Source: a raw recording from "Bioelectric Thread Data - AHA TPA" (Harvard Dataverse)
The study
Fibrin threads are seeded with human iPSC-derived cardiomyocytes (WTC-GCaMP6f line) and 5% human cardiac fibroblasts, and are meant to carry excitation between pieces of heart tissue. The set covers threads made and matured under different conditions.

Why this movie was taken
It is one of repeated, non-independent trials on one thread, unpaced or paced at 0.5-2 Hz. It was taken an hour after the series, and the log says to ignore it, reason unknown. RPMI/B27 culture is inferred from file names. Four panels show one field, 60 µm per displayed pixel (logged 12 mm field); channel identities are inferred. Top: voltage dye di-4-ANEPPS, raw (left) and -dF/F, 0-2% (right), dominated by motion and vibration and not a reliable voltage readout. Bottom: calcium sensor GCaMP6f, raw (left) and dF/F, 0-18.2% (right), bright = higher calcium. Change is relative to a running baseline (2 s top, 4 s bottom), lightly smoothed, damped in dim areas. There are 409 frames of 20 ms, averaged from 1 ms frames (0-8.18 s, whole recording). Twelve trigger pulses: first at 0.28 s, then every 0.714 s; site logged "top right". Motion is uncorrected; edge flicker may be movement and nearby glow scattered light. Use of a contraction blocker is not recorded.

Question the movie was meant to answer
How does calcium signal in the thread vary over time and space during pacing, and how does it relate to the stimuli, if at all?

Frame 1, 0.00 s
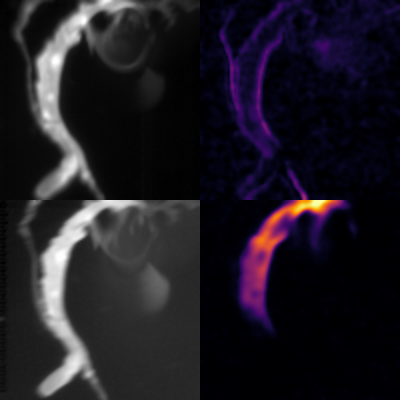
This is a fibrin thread seeded with human iPSC-derived cardiomyocytes carrying GCaMP6f, plus a few cardiac fibroblasts. It curves down from the top of the field and forks into a stubby end and a thin strand. In working cardiac tissue, gap junctions pass depolarization from cell to cell. Each action potential opens L-type calcium channels, the sarcoplasmic reticulum releases more calcium, the myofilaments contract, and SERCA and the sodium-calcium exchanger then clear the calcium. GCaMP6f reports that slower calcium cycle rather than the action potential itself. Pulses every 0.714 s (1.4 Hz) will test whether the thread follows the stimulus one-to-one, skips beats or keeps its own rhythm.

The thread is already active: calcium is elevated 0.28 s before the first logged pulse, so that pulse cannot have caused it. Pacing was probably already running: paced recordings of this thread at 1.1 and 1.6 Hz also open in mid-beat, whereas two unpaced ones stay quiet for over 6 s. A spontaneous beat can't be excluded. Calcium is highest where the thread meets the top of the field, intermediate along the curved shaft, and near baseline at the fork and below. That gradient could be a wave travelling down the thread, a transient decaying unevenly, or weaker cells lower down; one frame cannot tell. The thin outlines in the voltage panel follow the thread's edges, as movement would produce, so they are not evidence of depolarization.

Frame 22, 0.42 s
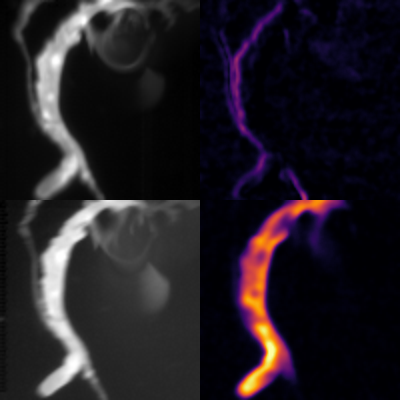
A single wave of excitation has run down the thread, which settles the opening question: the first gradient was a travelling wave, not uneven decay or weak lower cells. Calcium rose in the shaft, then at the fork by about 0.08 s, and in the stubby branch by 0.14-0.20 s. That is roughly 2-3 cm/s by eye, slow but plausible for iPSC-derived cardiomyocytes, whose gap junctions and sodium current are often immature. The cells probably pass depolarization along, each releasing its own calcium, since diffusing calcium would be far slower.

The fork and stub had already risen before the 0.28 s pulse, so their continued climb belongs to this earlier beat. By 0.42 s calcium is falling at the top of the thread while the lower end is near its peak, as expected if the top fired first. No second upstroke follows the pulse so far; the cells may still be refractory, or the pulse may not have captured. The thin strand brightens only near the fork, where its dimness limits the readout.

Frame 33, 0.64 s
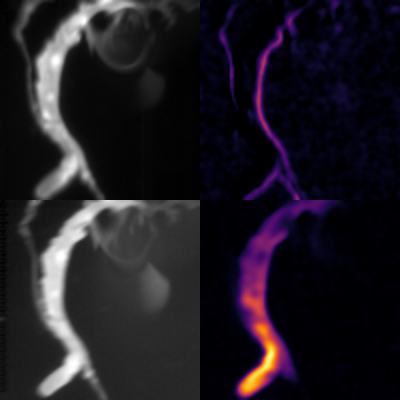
The thread is recovering from its first beat in the order it fired. Between 0.42 and 0.64 s, calcium falls to about a quarter of its peak where the thread meets the top of the field and below half along the bend, while the fork and stubby branch have only begun to decline. At 2-3 cm/s the roughly 13 mm route takes about half a second, so late activation is enough to explain the lag, without slower clearance at the lower end. SERCA and the sodium-calcium exchanger are presumably doing the clearing.

The 0.28 s pulse has now gone 0.36 s without a new upstroke at the top, where a captured wave should enter. It probably failed to excite the thread, either because the cells were still refractory or because it was too weak.

The edge signal switches from the thread's outer to its inner side around 0.54 s, indicating that the thread swings outward. It alternates at nearly 3 Hz, faster than the beat, and similar swings occur in an unpaced recording that is quiet for most of its length, so vibration is likelier than a twitch.

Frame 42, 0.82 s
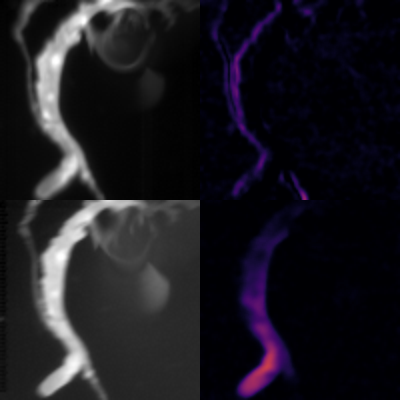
The whole thread is now clearing calcium, and the lower end has joined the decline. The fork and stubby branch lose roughly half their signal between 0.64 and 0.82 s, while the upper shaft nears baseline. Once it starts, the fall at the lower end is brisk, which supports the earlier view that the lag comes from the wave arriving late rather than from slower clearance.

No new upstroke appears anywhere in the thread, now 0.54 s after the first pulse, which strengthens the case that it failed to excite these cells. The next pulse, due near 0.99 s, should find the upper thread further recovered than the branch.

The edge signal returns to the thread's outer side between 0.72 and 0.80 s, indicating that the thread moves back inward without a calcium rise, as vibration would.

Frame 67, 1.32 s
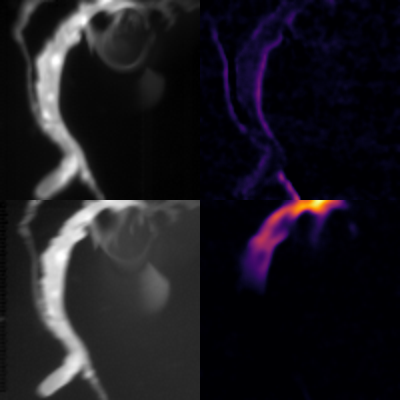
The thread launches its second beat. Calcium rises where it meets the top of the field between 0.98 and 1.08 s, just after the 0.99 s pulse and on the side where the stimulus site is logged. The pulse may therefore have captured, but one coincidence cannot rule out a spontaneous beat. By 1.32 s the front is about halfway down the shaft, again at roughly 2-3 cm/s, so depolarization is probably passing between coupled cells along the same route. The top is still climbing, while the fork and stubby branch have fallen close to baseline and wait for the wave.

The calcium pattern is nearing that at 0.00 s, suggesting a period of around 1.4 s, close to two pulse intervals. Either 2:1 capture or an intrinsic rhythm would fit, but unpaced recordings of this thread show only one beat in 8 s, starting partway down the shaft, which favours pacing. The 1.71 s pulse will help test this.

Inside the shaft a faint voltage-dye change, about 0.1%, moves down with the wave, its upstroke a few hundredths of a second ahead of calcium's. That is what depolarization should do, and contraction should lag calcium instead, but the change is small. The edge flicker does not follow the wave and is better explained by vibration.

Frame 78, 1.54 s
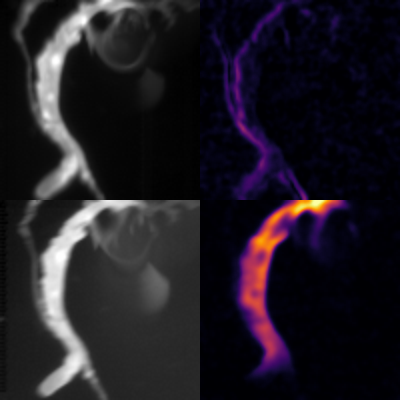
The second wave has swept down the lower shaft and is entering the fork at 1.54 s, with calcium just rising at the base of the stubby branch. The front covered roughly 5 mm in 0.22 s, about 2.3 cm/s, without stalling. That supports cell-to-cell spread of depolarization along the first beat's route. Behind it, shaft cells keep gaining calcium while the top stays near its maximum, so each cell's rise far outlasts the front's passage.

Two small spots in the shaft stay dimmer while the cells around them respond. They match the brightest spots of raw GCaMP6f, so steady fluorescence or detector saturation may shrink their relative change; they need not be conduction blocks.

The front reaches the fork about 1.4-1.5 s after the first beat did, strengthening the two-pulse-interval estimate without separating 2:1 capture from an intrinsic rhythm. The edge signal switches sides around 1.5 s while calcium rises smoothly, so motion remains a poor guide to excitation.

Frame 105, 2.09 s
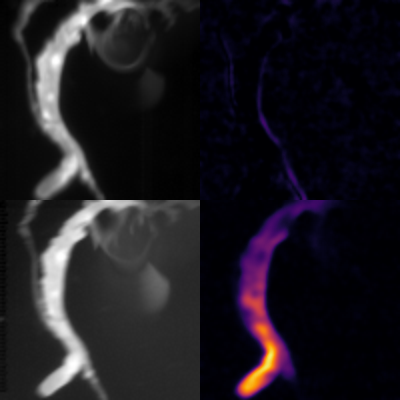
The second beat runs to the end of the thread and then gives way to recovery. Calcium fills the stubby branch by 1.64 s, about 2 mm in 0.1 s, so conduction holds near 2 cm/s to the tip. The fork and branch keep climbing until about 1.9 s. By then the top, near its maximum until about 1.72 s, is already falling; by 2.09 s it is low while the branch has barely begun to decline. This repeats the first beat's order of recovery, as expected if late activation sets most of the lag.

The 1.71 s pulse arrives while calcium at the top is still high, and no new upstroke follows by 2.09 s. Those cells were probably still refractory, as may also have been true at 0.28 s. This fits 2:1 capture, but an intrinsic rhythm near 1.4 s would also be silent here, so the pulse discriminates less than I suggested; drift between beats and pulses would be more telling.

The edge signal switches sides several times within this one smooth transient, which further favours vibration or rebound.

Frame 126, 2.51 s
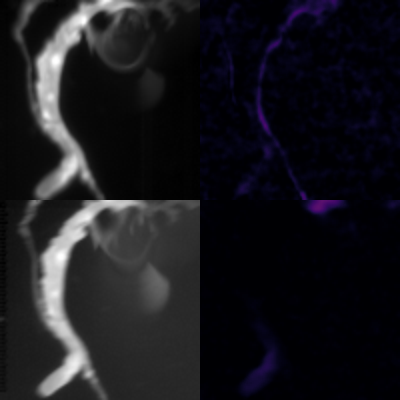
The thread finishes its second recovery and starts a third beat. Calcium clears from the top downward, reaching a low level along the upper shaft by about 2.4 s. The fork and stubby branch, near maximum at 2.09 s, lose about half their signal by 2.25-2.3 s and most of it by 2.51 s. Once their decline starts it is brisk, so late activation remains a sufficient explanation for the lag.

Calcium at the top is still flat at 2.45 s but clearly raised at 2.51 s, less than 0.1 s after the 2.42 s pulse. The second beat began similarly soon after its pulse, two intervals earlier. This repeated timing strengthens 2:1 capture, with alternate pulses meeting refractory cells, but two matched beats cannot exclude an intrinsic rhythm near 1.43 s.

A separate spot of dim tissue at the far right along the top begins its own calcium rise near 2.17 s, before the pulse, and peaks near 2.43 s. It stays about half a millimetre wide and does not spread, so a few poorly coupled cells probably fired alone. The second beat started with the same delay without it, so it is unlikely to be what triggers the thread.

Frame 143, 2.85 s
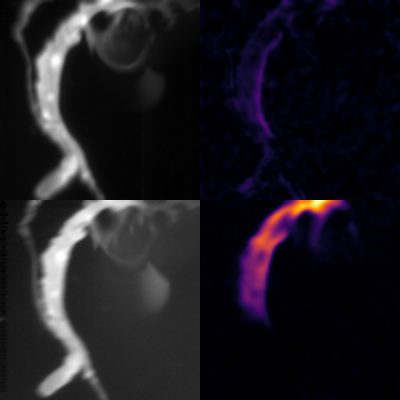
The third beat repeats the second along the same route. Calcium climbs where the thread meets the top of the field while the front moves down to the lower shaft by 2.85 s, covering roughly 3.5-4 mm since 2.69 s, again about 2-2.5 cm/s. The second wave was similarly placed at the same delay after its pulse, so conduction and timing are reproducible, although that still doesn't exclude an intrinsic rhythm.

The fork and stubby branch lose their last displayed residue by about 2.69 s, before this wave arrives. The display resets to a running baseline, though, and raw GCaMP6f there is still falling slowly when the front arrives, so calcium is low but probably not fully at rest between beats.

Calcium also rises in a faint strand running from the top beside the rounded body, and in a small separate patch on that body's far side. The strand may contain coupled cells, though scattered light or movement could contribute; the patch rises as promptly after the pulse as the top of the thread does.

The two dimmer shaft spots return in place as the front passes them, which supports a fixed optical cause. A faint voltage-dye change again runs down the shaft with the front, as depolarization would, but the earlier glow in the branch precedes the wave and cannot be read that way.

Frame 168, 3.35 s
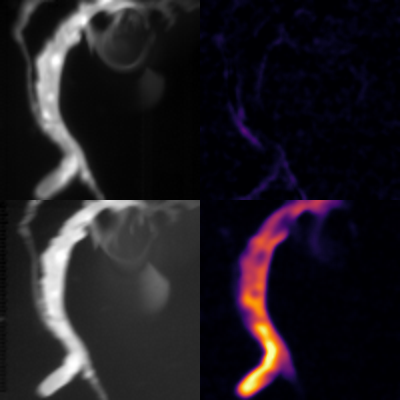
The third wave completes its run, and the upper thread turns to recovery. Calcium reaches the fork by 2.93 s, enters the stubby branch by 3.01 s and fills it by 3.09 s. The front is still moving at roughly 2-3 cm/s, so coupled cells carry excitation to the tip without stalling. The top starts to fall by about 3.19 s and is well down by 3.35 s, while the fork and branch approach their maximum.

The 3.14 s pulse produces no second upstroke in the thread over the next 0.2 s. Calcium near the logged stimulus side is still high when it arrives, so those cells were probably refractory, as at 1.71 s. Yet the small dim patch on the far side of the rounded body, which faded without refiring after the 1.71 s pulse, brightens again by about 3.3 s. The change is only about 1%, but it suggests that this pulse excited some tissue and that the excitation did not get into the thread.

The fork and branch show a larger relative rise than most of the shaft. They may release more calcium, but differences in background or detector saturation could also explain it. Diffuse voltage-dye signal shifts into the fork and branch around 2.93-3.01 s, close to the calcium upstroke, as depolarization would, though movement is strong near the fork.

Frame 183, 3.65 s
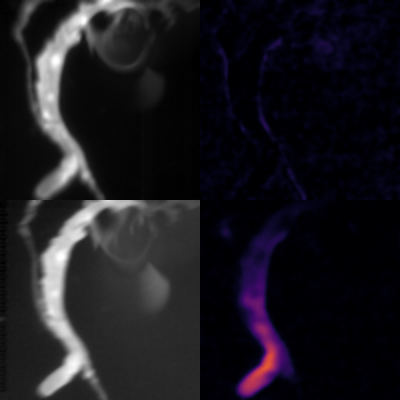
The thread clears calcium from its third beat, again from the top downward. Calcium where it meets the top of the field falls to near baseline by 3.65 s and the upper shaft retains little, while the fork and stubby branch hold near maximum until about 3.45 s, then lose roughly half in 0.2 s. That timing after the pulse closely matches the second beat, so recovery is as reproducible as conduction, presumably through SERCA and the sodium-calcium exchanger.

The transient also shortens along the route: its width at half height is about 0.8 s at the top but 0.6-0.7 s at the fork and tip. Late activation therefore more than accounts for the order of recovery, and cells at the lower end clear their calcium at least as fast.

No upstroke follows the 3.14 s pulse in the thread within 0.51 s, while the patch beyond the rounded body, which had refired, now fades. The upper cells have largely recovered calcium before the 3.85 s pulse, where 2:1 capture predicts a fourth beat.

The thin strand alongside the shaft's outer side shows an event of its own: one small spot brightens from about 3.3 s, peaks near 3.55 s and fades. The thread's wave passed long before, so a small group of cells probably fired independently.

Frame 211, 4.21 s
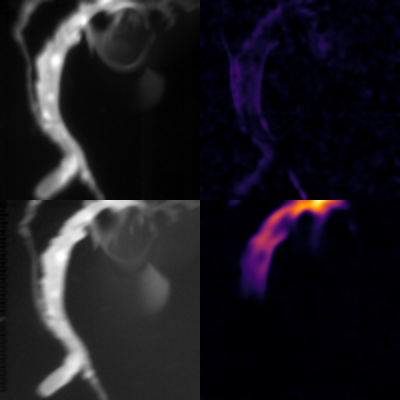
The thread fires the fourth beat that 2:1 capture predicted for the 3.85 s pulse. Calcium is flat at 3.83 s but rising by 3.93 s where the thread meets the top of the field. By 4.21 s the front is about halfway down the shaft, still at roughly 2-3 cm/s, while the top keeps climbing, so cell-to-cell conduction is again reproducible.

The new beat begins before the last one has finished clearing: the fork and branch still hold residual calcium at 3.93 s, and it falls to a low level by about 4.1 s, ahead of the front.

Three successive onsets now fall within 0.1 s after alternate pulses, without visible drift. An intrinsic rhythm would have to lie very close to 1.43 s, and unpaced recordings of this thread show nothing so fast. The first beat, before any logged pulse, already fitted that spacing, so unlogged pacing probably preceded the recording.

A faint voltage-dye change again runs down inside the shaft with the calcium upstroke, as depolarization would. The glow over the branch, where calcium is still low, comes too early to belong to this wave.

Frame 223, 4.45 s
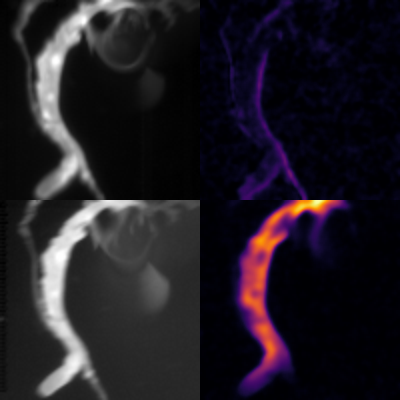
The fourth wave completes its descent, with coupled cells carrying depolarization through the lower shaft and into the stubby branch. Calcium reaches the fork by about 4.37 s, enters the branch by 4.41 s and extends along most of it by 4.45 s, while still low there. That is roughly 6 mm in 0.24 s, about 2.5 cm/s, with no pause at the fork. Arrival there, a little over 0.5 s after the 3.85 s pulse, matches the previous two beats, so conduction shows no fatigue.

Mid-shaft cells continue brightening for over 0.2 s after the front passes. GCaMP6f's own response contributes, but slow calcium release in immature cardiomyocytes probably does too, since they often lack well-developed T-tubules.

The top remains near its maximum, so 2:1 capture predicts that the 4.56 s pulse will find refractory cells. Diffuse voltage-dye signal again reaches the fork with the calcium front, but the edge signal switching to the inner side shows simultaneous movement.

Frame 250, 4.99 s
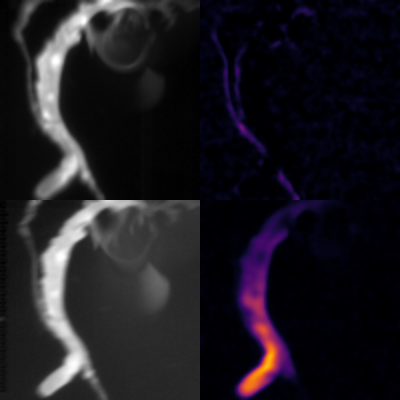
The thread finishes its fourth beat and begins recovering, still from the top downward. Calcium fills the stubby branch by about 4.53-4.63 s and peaks there and at the fork around 4.73-4.85 s. Where the thread meets the top of the field, it has been falling since about 4.63 s and is near baseline by 4.99 s.

The 4.56 s pulse lands as the top leaves its maximum, and no upstroke follows in the thread in 0.43 s, as 2:1 capture predicts. The small patch beyond the rounded body does respond: it has faded by the pulse and brightens again by about 4.7 s, while the thread beside it is falling. The pulse therefore probably excited tissue near the stimulus side, and the thread rejected it.

The transient at the top lasts roughly 1.1 s, longer than the 0.714 s pulse interval. If the action potential is similarly prolonged, refractoriness would explain why alternate pulses fail in the thread, but GCaMP6f's own decay lengthens the signal and the faint voltage-dye change cannot give a duration.

At 4.99 s the branch is again no brighter than the fork, although it fired later, in keeping with its shorter transient. The edge signal switches sides repeatedly during this smooth decline, consistent with vibration.

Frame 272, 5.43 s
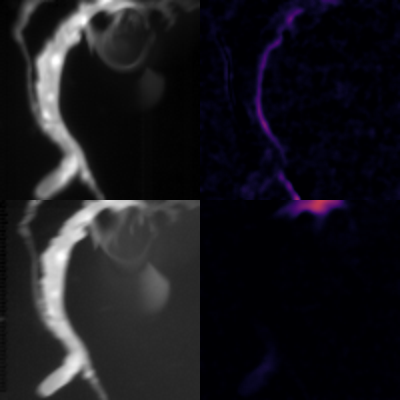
The thread finishes clearing its fourth beat and starts a fifth. The upper shaft reaches baseline by about 5.2 s. The fork and stubby branch lose roughly half their calcium by 5.13 s and most by 5.29 s, leaving a faint residue at 5.43 s. As before the fourth beat, the top re-excites before the lower end has fully recovered.

Calcium at the top is flat at 5.29 s, just after the 5.28 s pulse, but has risen by 5.35 s beside the shaft, above the rounded body. By 5.43 s it has strengthened and spread about 2 mm toward the shaft, again near 2.5 cm/s, so cell-to-cell conduction is probably resuming. The true origin may lie beyond the field.

This fourth consecutive onset, 0.03-0.05 s after an alternate pulse, strengthens 2:1 capture; an intrinsic rhythm would have to match two pulse intervals to within about 0.01 s. The edge signal switches sides while the shaft's calcium falls or stays at baseline, as movement would.

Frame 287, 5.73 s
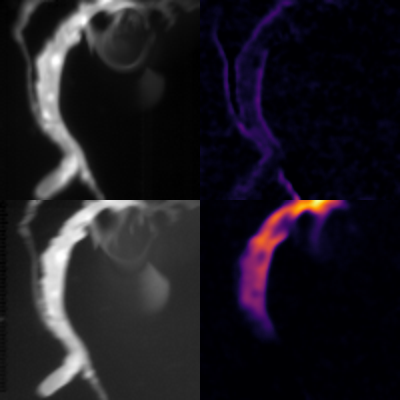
The fifth wave runs down the shaft in an even progression, as expected if each stretch of cardiomyocytes depolarizes the next through gap junctions. From 5.49 to 5.73 s the calcium front moves from just below the upper bend to the lower shaft, roughly 6.5 mm at about 2.5-3 cm/s, without stalling. It is about where the third wave was at the same delay after its pulse. The fork and stubby branch lose their last displayed residue by about 5.57 s, although raw GCaMP6f is still drifting down there, so they are nearly rather than fully recovered when it arrives.

Around the bend, calcium rises slightly farther down the thread's inner side than its outer side. The shorter inner path could explain this, though a larger signal there would look similar.

The top is still climbing, so its long rise should again leave those cells unready for the 5.99 s pulse. The strand beside the rounded body brightens with the top. A faint voltage-dye change moves down the shaft with the calcium upstroke, as in earlier beats and as depolarization would; the glow over the branch at 5.63 s comes before the wave and is better explained by movement.

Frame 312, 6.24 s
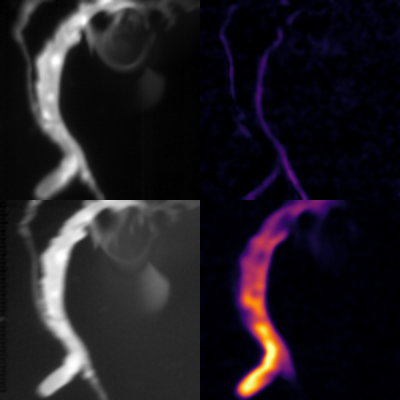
The fifth wave reaches the tip of the thread, and the upper cells then begin to recover. Calcium reaches the fork by 5.81 s, about 0.53 s after the 5.28 s pulse, and extends along most of the stubby branch by 5.89 s, still at roughly 2-2.5 cm/s. The coupled path therefore remains intact, with timing like earlier beats.

Calcium at the top is still near its maximum when the 5.99 s pulse arrives. It then falls steadily through 6.24 s without a new upstroke, again consistent with refractory cells and 2:1 capture of the thread. The small patch beyond the rounded body, however, brightens again within about 0.1 s of the pulse, as after 4.56 s, so the stimulus is still exciting some cells near its own side.

The rise itself is alike along the route: calcium takes about 0.3 s to climb from a tenth to nine-tenths of its height at the top, at the fork and in the branch. Release and the sensor therefore seem similarly slow throughout, and the lower end differs mainly in when it fires and in its somewhat briefer transient.

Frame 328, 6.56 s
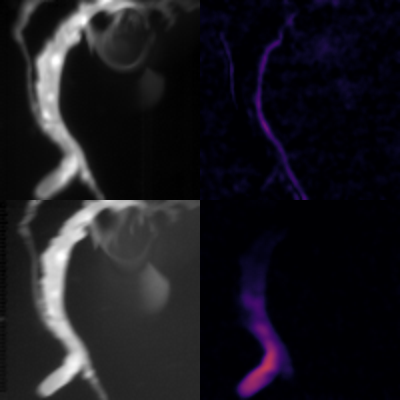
The thread clears its fifth calcium load, and each stretch of cells fades in place rather than passing a new signal along. From 6.24 to 6.56 s calcium reaches baseline at the top of the thread and nearly so along the upper shaft, while the fork and stubby branch drop from near maximum to roughly 40-45%. A brighter patch in the lower shaft stays put as it dims, so cells there probably have a larger or later transient, each presumably clearing its own calcium through SERCA and the sodium-calcium exchanger.

The branch was at a similar level at the same delay after the 4.56 s pulse, so recovery shows no slowing between beats.

The 5.99 s pulse has produced no upstroke in the thread in 0.57 s, although the small patch beyond the rounded body responded, so the failure probably lies in the thread's readiness or in conduction toward it rather than in a pulse too weak to excite anything. Under 2:1 capture, the 6.71 s pulse should meet recovered upper cells and start a sixth beat. The edge signal switches sides and back during this smooth fall, as motion would.

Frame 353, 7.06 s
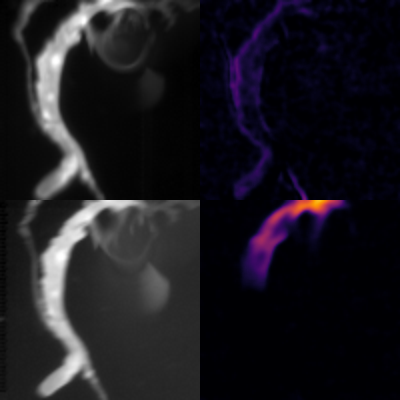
The thread fires the sixth beat that 2:1 capture predicted for the 6.71 s pulse. Calcium at the top is flat at 6.72 s but raised by 6.82 s, again beginning beside the shaft above the rounded body, so the excitable source has not shifted. From 6.90 to 7.06 s the front runs through the bend to about mid-shaft, roughly 4 mm at 2.5-3 cm/s. Cells behind it keep brightening, as slow release after a passing depolarization would produce.

The fork and branch meanwhile bring their calcium down, with only a trace left by 6.98 s, well before the front is due. Conduction delay thus lets the two ends occupy opposite phases of the cycle.

This is the fifth consecutive onset within about 0.05 s of an alternate pulse, and the beats have kept a spacing of 1.43 s to within about 0.01 s. A free rhythm that close to two pulse intervals is not strictly excluded without a changed pacing rate, but 2:1 capture is much likelier. A faint voltage-dye change follows the front down the shaft, as depolarization would, while the glow over the branch at 7.06 s precedes the wave and probably reflects movement.

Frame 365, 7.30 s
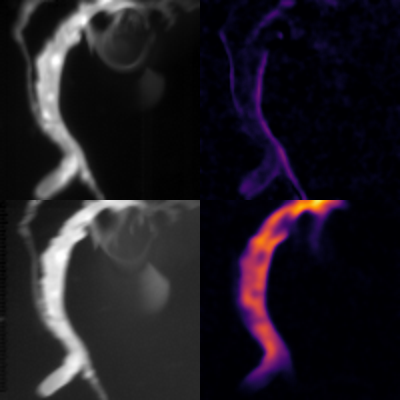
The sixth wave carries excitation through the rest of the shaft and into the stubby branch. The calcium front moves from mid-shaft at 7.06 s to the fork by about 7.26 s and is well into the branch at 7.30 s. That is roughly 6-6.5 mm in even steps, about 2.5-3 cm/s. Arrival at the fork, again a little over 0.5 s after the alternate pulse, shows that coupling along this route has stayed stable over the recording.

Cells just above the fork gain more relative signal than mid-shaft cells, so they brighten sooner to the eye. Relative to their own maximum, both rise over about 0.3 s, so this reflects a larger relative transient, or less background, rather than faster release.

Cells at the top remain near maximum, so 2:1 capture predicts that the 7.42 s pulse will fail in the thread. The voltage panel's edge signal flips to the inner side near 7.2 s while calcium rises smoothly, again indicating movement.

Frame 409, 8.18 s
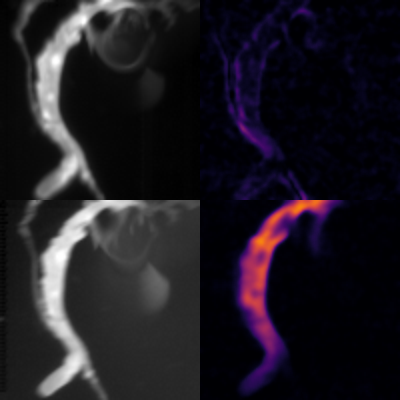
The thread breaks its two-pulse pattern with a premature seventh beat. The sixth wave fills the stubby branch by 7.44 s, and calcium at the top falls until about 7.65 s. It then climbs again, about 0.9 s after the previous onset rather than 1.43 s, and well before the 8.13 s pulse that 2:1 capture predicted would fire.

The wave enters from the same side as before but about 0.2 s later after the 7.42 s pulse than usual. The small patch beyond the rounded body responds to that pulse promptly, within about 0.1 s, as it did to the last few intermediate pulses. The pulse therefore excited tissue, and a slow passage through incompletely recovered cells may have carried it into the thread; a spontaneous or re-entrant beat remains possible. Neither fixed 2:1 capture nor a strictly regular rhythm explains the whole recording. Upper cells evidently can re-excite after about 0.9 s, while calcium is still partly raised.

The front overtakes incomplete recovery, reaching the upper bend by 7.84 s and, by 8.18 s, the fork, where calcium has just turned upward. That is roughly 2-2.3 cm/s, slightly slower than earlier waves, and each region's rise starts from residual calcium and is smaller at the top. The branch below is still declining. The recording ends too soon to judge the 8.13 s pulse.

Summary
Human iPSC-derived cardiomyocytes make this fibrin thread a one-way excitable cable here. Depolarization presumably passes through gap junctions; each cell then releases calcium, probably clears it with SERCA and the sodium-calcium exchanger, and becomes ready again. GCaMP6f shows seven waves, all entering at the top of the field, beside the logged stimulus side, and running toward the fork and stubby branch at roughly 2.5 cm/s (the last had just reached the fork at the end). The first wave was already under way at 0.00 s, before any logged pulse. Five more began 0.03-0.05 s after the pulses at 0.99, 2.42, 3.85, 5.28 and 6.71 s, and reached the fork about half a second after the pulse. The pulses between them produced no prompt upstroke in the thread. Because the lower end fires later, it stays loaded while the top recovers (3.65 s); its own transient is, if anything, shorter. A seventh, premature wave began near 7.65 s and overtook residual calcium in the lower thread (8.18 s).

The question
Calcium rises and clears as repeated top-to-bottom waves along one route: 0.00 and 5.73 s show the front in the lower shaft, 1.54 s at the fork, and 3.65 s recovery from the top. From 0.99 to about 7.4 s, beats follow every second pulse, 1.43 s apart to within about 0.01 s. This is most simply 2:1 capture of the thread, probably because intermediate pulses meet refractory cells. A free rhythm is unlikely: two unpaced recordings of this thread show one beat each in 8 s, and the one mapped started in the lower shaft. The first wave fits a pulse near -0.43 s, and other paced recordings also open in mid-beat, so pacing probably began before the recording. The onset near 7.65 s breaks the pattern, and the final pulse cannot be judged. The voltage panel's edges show mostly vibration near 2.8 Hz, but a change of about 0.1% inside the thread travels just ahead of calcium and is absent after the intermediate pulses up to 5.99 s. It is probably depolarization, too faint to time recovery.

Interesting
1. A small dim patch beyond the rounded body follows every second pulse at first, but from 3.14 s it brightens after every pulse while the thread keeps to every second one. Pulses the thread ignored therefore probably excited something. I am fairly sure of the responses, since a neighbouring empty area shows none, but not that the patch is connected to the thread. A wider field covering the stimulus site would show where excitation stops.

2. The thread fires early, about 0.9 s after the previous onset and 0.2-0.3 s after the 7.42 s pulse, to which the patch responded promptly. Delayed conduction into the thread, a spontaneous focus or re-entry could explain it. The early timing is clear; the cause is not. Longer, wider recordings with varied pulse timing and strength would separate them.

3. In the main series, about an hour earlier, this thread followed every pulse at 1.6 Hz, yet here it follows only alternate pulses at 1.4 Hz. Longer refractoriness in ageing tissue, cooling, or a weaker or shifted stimulus contact could explain this. The difference is clear; the cause is unknown, and the log says to ignore this recording. Repeating the rates while logging temperature and stimulus threshold, with contraction blocked so voltage can be read, would test it.

